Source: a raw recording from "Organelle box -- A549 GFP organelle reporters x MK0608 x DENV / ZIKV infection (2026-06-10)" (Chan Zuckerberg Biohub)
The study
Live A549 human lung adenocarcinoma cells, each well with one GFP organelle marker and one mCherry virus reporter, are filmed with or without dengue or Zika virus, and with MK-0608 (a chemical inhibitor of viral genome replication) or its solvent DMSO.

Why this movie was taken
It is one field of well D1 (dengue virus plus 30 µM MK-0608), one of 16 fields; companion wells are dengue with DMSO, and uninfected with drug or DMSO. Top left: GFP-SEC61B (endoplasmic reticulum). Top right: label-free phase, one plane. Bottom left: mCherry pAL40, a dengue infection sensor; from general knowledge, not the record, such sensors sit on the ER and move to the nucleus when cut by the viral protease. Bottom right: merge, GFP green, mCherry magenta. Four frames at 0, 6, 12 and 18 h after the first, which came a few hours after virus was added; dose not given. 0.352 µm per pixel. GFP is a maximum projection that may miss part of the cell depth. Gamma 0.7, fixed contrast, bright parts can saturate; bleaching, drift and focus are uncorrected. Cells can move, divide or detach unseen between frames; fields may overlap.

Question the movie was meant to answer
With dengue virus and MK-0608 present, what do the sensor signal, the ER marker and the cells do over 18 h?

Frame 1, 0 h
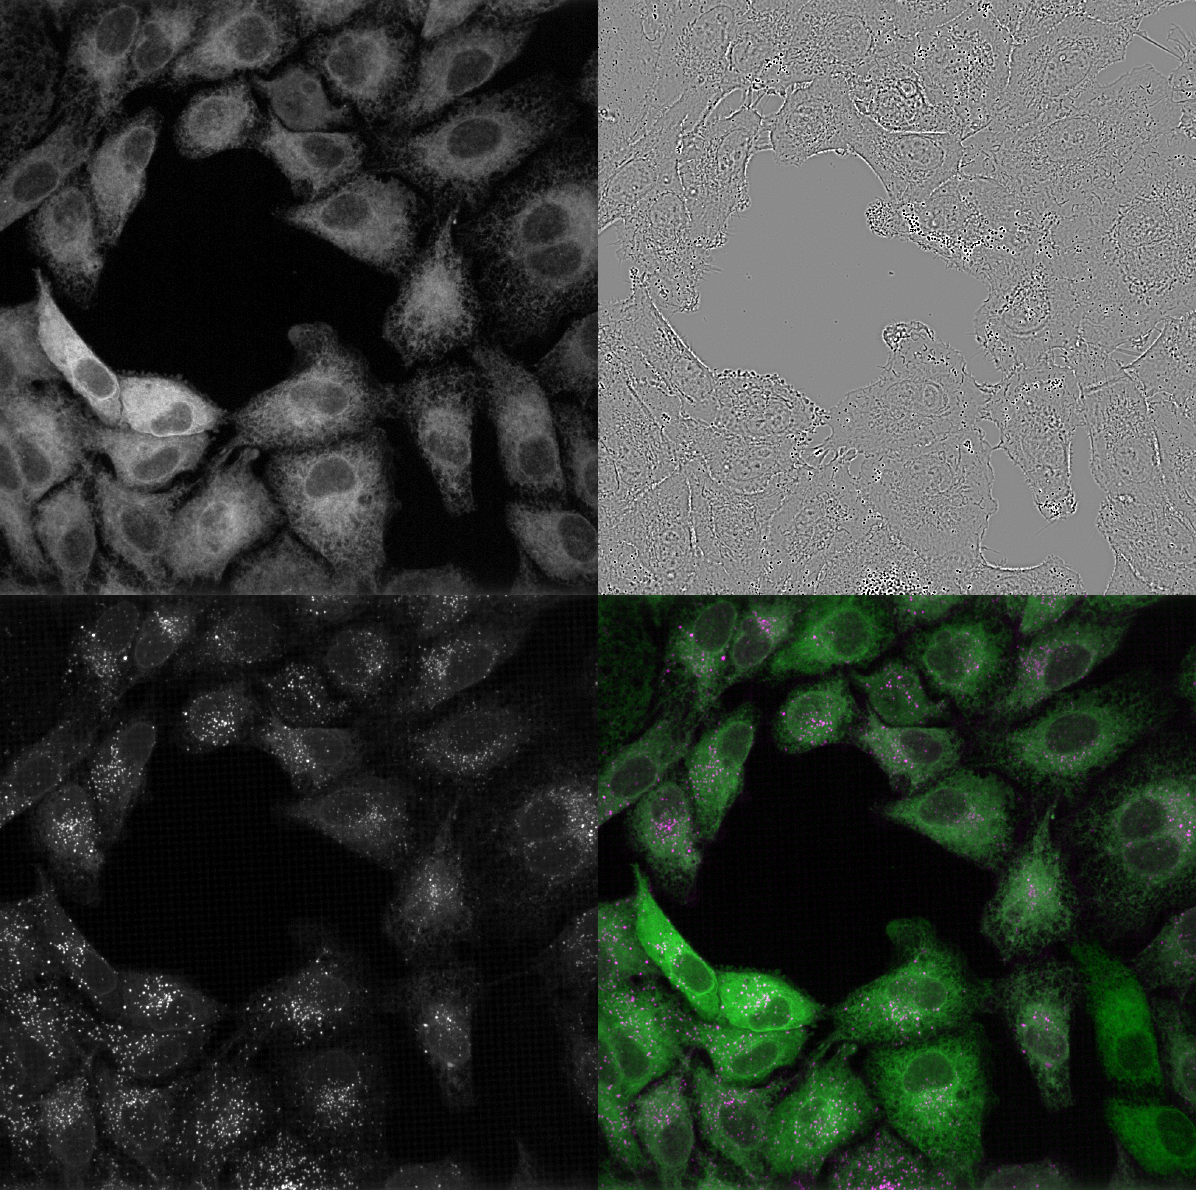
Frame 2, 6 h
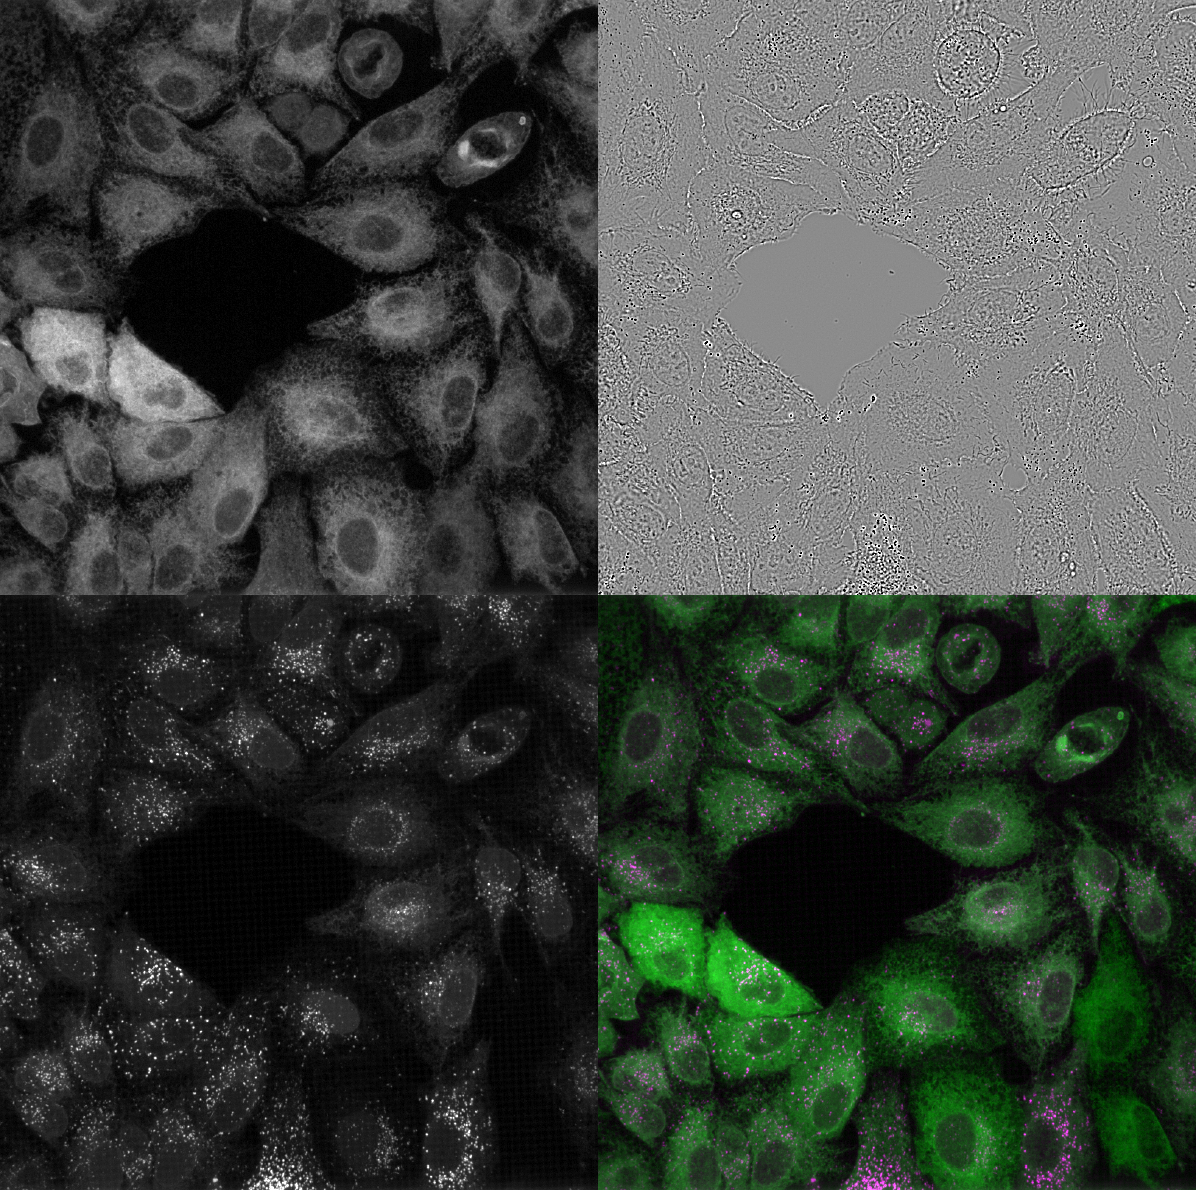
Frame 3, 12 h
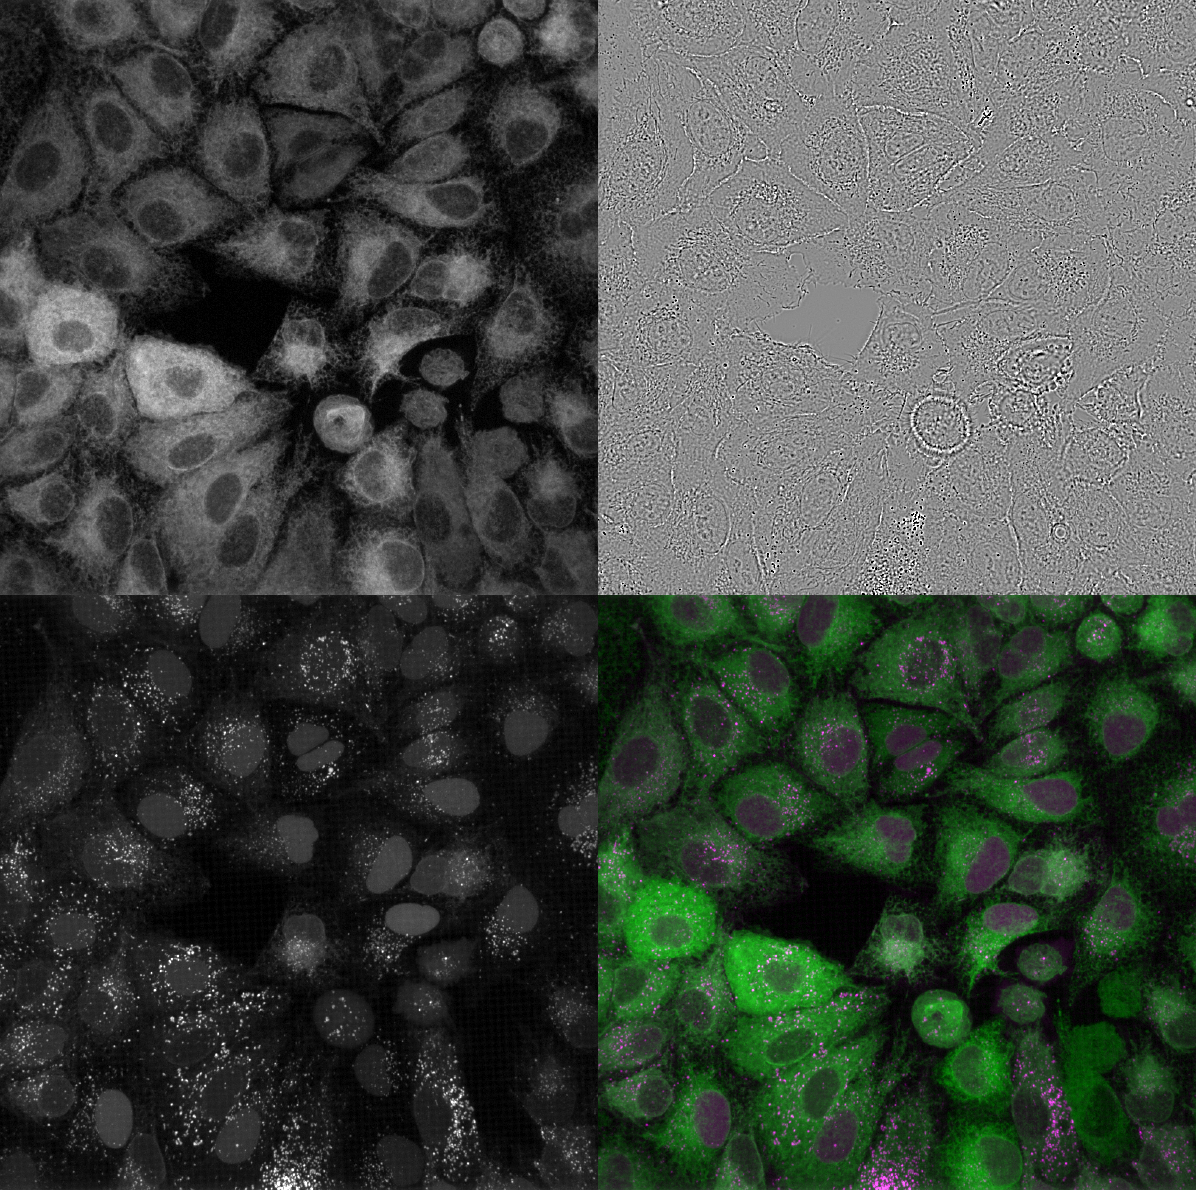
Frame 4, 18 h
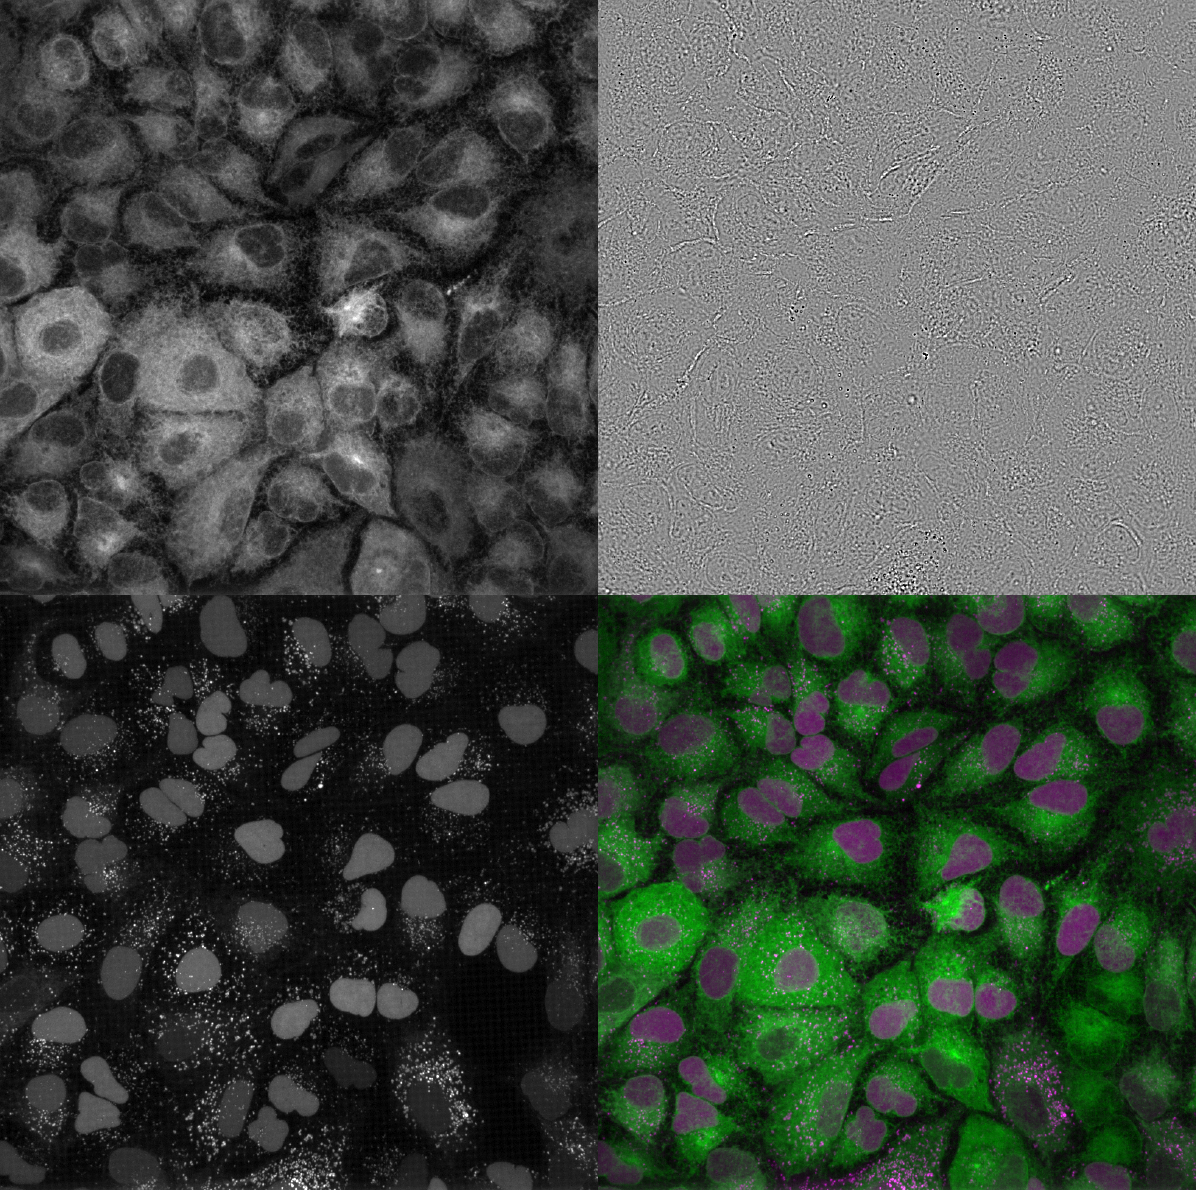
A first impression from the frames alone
MK-0608 separates protease readout from ER remodelling: nuclei fill late but the ER stays near-normal. In the frames, about half the nuclei are filled at 12 h and nearly all at 18 h, with the sensor haze falling, while most cells keep a reticular SEC61B network. The field comparisons in the notes put nuclear mCherry close to dengue-DMSO at 18 h (0.18 against 0.23-0.24), yet dense SEC61B at about 3% of field area against 10-13%. Established knowledge: protease is catalytic and nuclear mCherry accumulates, so little viral protein could trip the sensor. Inference: ER condensation needs a higher dose of viral protein or RNA. Alternatives are that ER condensation simply lags cleavage by several hours, or that the nucleoside analogue affects the ER separately.

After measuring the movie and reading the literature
Antiviral holds back ER clumping despite sensor signal
In two fields of dengue-exposed cells given a replication inhibitor, most nuclei light up with the infection sensor by 18 hours but only 15 of 88 clearly lit cells have a strongly clumped endoplasmic reticulum, against 64 of 96 without drug; whether this is a slowed infection or a true separation is not settled.

Untested first: viral protein and RNA, anything after 18 h, a second well per condition. The cause is therefore inferred.

Dengue protease frees an ER-tethered mCherry sensor, which enters the nucleus; dengue also gathers the ER into a bright mass beside it. Does MK-0608 separate the two?

What is seen is clear. With drug, clearly filled nuclei number 9 and 16 at 12 h and 40 and 48 at 18 h in two fields of one well. With DMSO they number 19 and 7 at 6 h, 51 and 35 at 12 h. Uninfected fields stay near zero. At 18 h, 15 of 88 filled drug cells have condensed ER, against 64 of 96 with DMSO. Dense SEC61B covers about 1% of the drug fields, 6.5-9% of the DMSO fields and 0.2-0.3% of uninfected ones. The pictures agree.

The interpretation is only partly supported. Nuclear brightness nearly matches DMSO (0.18 against 0.22-0.23), but it probably saturates, and the nuclear-to-cytoplasmic ratio does not match: about 9 with drug, 15-18 with DMSO. Adjusting for that ratio shrinks the drug effect on ER condensation from 0.71 to 0.81; crowding, nuclear size and other ER measures leave it there. At equal ratio (9-12), condensed cells are 7 of 30 with drug, 4 of 16 in one DMSO field and 11 of 16 in the other. The first reader's refuting result thus appears in one control field and not the other.

A plain 6-hour delay fails too. Drug at 12 h resembles DMSO at 6 h (9 of 25; 8 of 26), but drug at 18 h (15 of 88) lies well below DMSO at 12 h (46 of 86). I favour an infection both delayed and slowed by incomplete inhibition, read by a sensor that accumulates. Published EC50 values of 5-15 µM make leak at 30 µM plausible. A lasting dose threshold remains possible at about one in five; NS proteins can reshape the ER without RNA replication. Incoming genomes alone fit less well, since their translation plateaus early in yellow fever virus.

Maximum projection can make thick cells look condensed and can distort the nuclear ratio. All movies were processed alike and uninfected fields lack the effect, so projection is unlikely to create the contrast, but a well effect is not excluded.

The nearest paper I opened pairs such a sensor with an ER marker and finds both rising together in dengue. What is left as new is the mismatch under a nucleoside inhibitor, an expected kind of result shown in two fields of one well.

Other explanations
1) True dose threshold: protease-positive cells hold too little NS protein to condense the ER and would stay so. About 22%. For: the residual 0.81; failure of a pure 6-h shift; C1_9. Against: C1_7 shows no gap at equal N/C; some drug cells do condense; no later time point.
2) Sensor fired mainly by translation of incoming genomes with replication fully blocked. About 8%. For: yellow fever incoming genomes are translated without replication and the reporter signal persists to 24 h. Against: that signal plateaus by 7 h, while filling here rises at 12-18 h (9 to 40, 16 to 48). Slow build-up of cleaved sensor could still account for this.
3) Drug acts on the ER and masks condensation. About 5%. Against: dense area 0.2% with drug vs 0.3% with DMSO, uninfected, one field each. Not tested in infected cells.
4) Well, projection, density or focus artefact. About 7%. GFP is a maximum projection, so thick or rounded cells can look condensed and partial depth can hide a mass; cytoplasm above or below the nucleus can alter N/C. Against: same processing for all movies, similar texture, crowding adjustment changes nothing. One well per condition cannot exclude a well effect, and C1_9 and C1_7 already differ.

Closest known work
Nearest: PMC9640912 (opened, passages). FlavER, an ER-anchored protease-released nuclear reporter with an ER marker in live dengue-infected U2OS cells; nuclear signal starts ~8 h, half-maximum ~14 h, and correlates with perinuclear ER signal. Same: sensor design and joint readout. Differs: no polymerase inhibitor in the passages read. Left as new: the two readouts compared cell by cell under a nucleoside inhibitor, and their mismatch.
PMC6714791 (opened, passages): tick-borne encephalitis NS proteins remodel the ER without viral RNA replication; different virus and method.
PMC10754076 (opened, passages): Zika ER clusters grow, merge and converge by the nucleus, so condensation is progressive; no nucleoside inhibitor in the passages read.
PMC4862633 (opened, passages): 7DMA (MK-0608) EC50 5-15 µM for flaviviruses; no ER imaging in the passages read.
PMC7157815 (opened, passages): translation of incoming yellow fever genomes detected without replication.
PMC11271582 (opened, passages; abstract): an NS4B inhibitor blocks dengue replication organelle formation, studied with a plasmid expression system; different target.
PMC5697845 (abstract only): dengue protease-released nuclear sensor.

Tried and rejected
A loose nuclear segmentation called unfilled cells 'filled', even in uninfected wells; replaced by edge and N/C rules. Absolute GFP threshold (>0.35) dropped: bright SEC61B clones in drug fields dominate it, and by it drug fields are not lower (5.1% and 12.4% vs 7.4% and 4.3% at 18 h). Matching on nuclear mCherry alone gives a larger gap (2.13 vs 3.27 at 0.18-0.22), but brightness did not predict the ER ratio significantly in any 12-18 h field, so N/C was preferred; this choice favours the lag reading. Ring polarity gave weaker differences (N/C 11-15: 2.46 vs 2.60, p=0.43). The pure 6-h shift I first favoured was rejected on counts. Some segmented outlines are puncta or merged nuclei. Ten literature searches found no report of the mismatch.

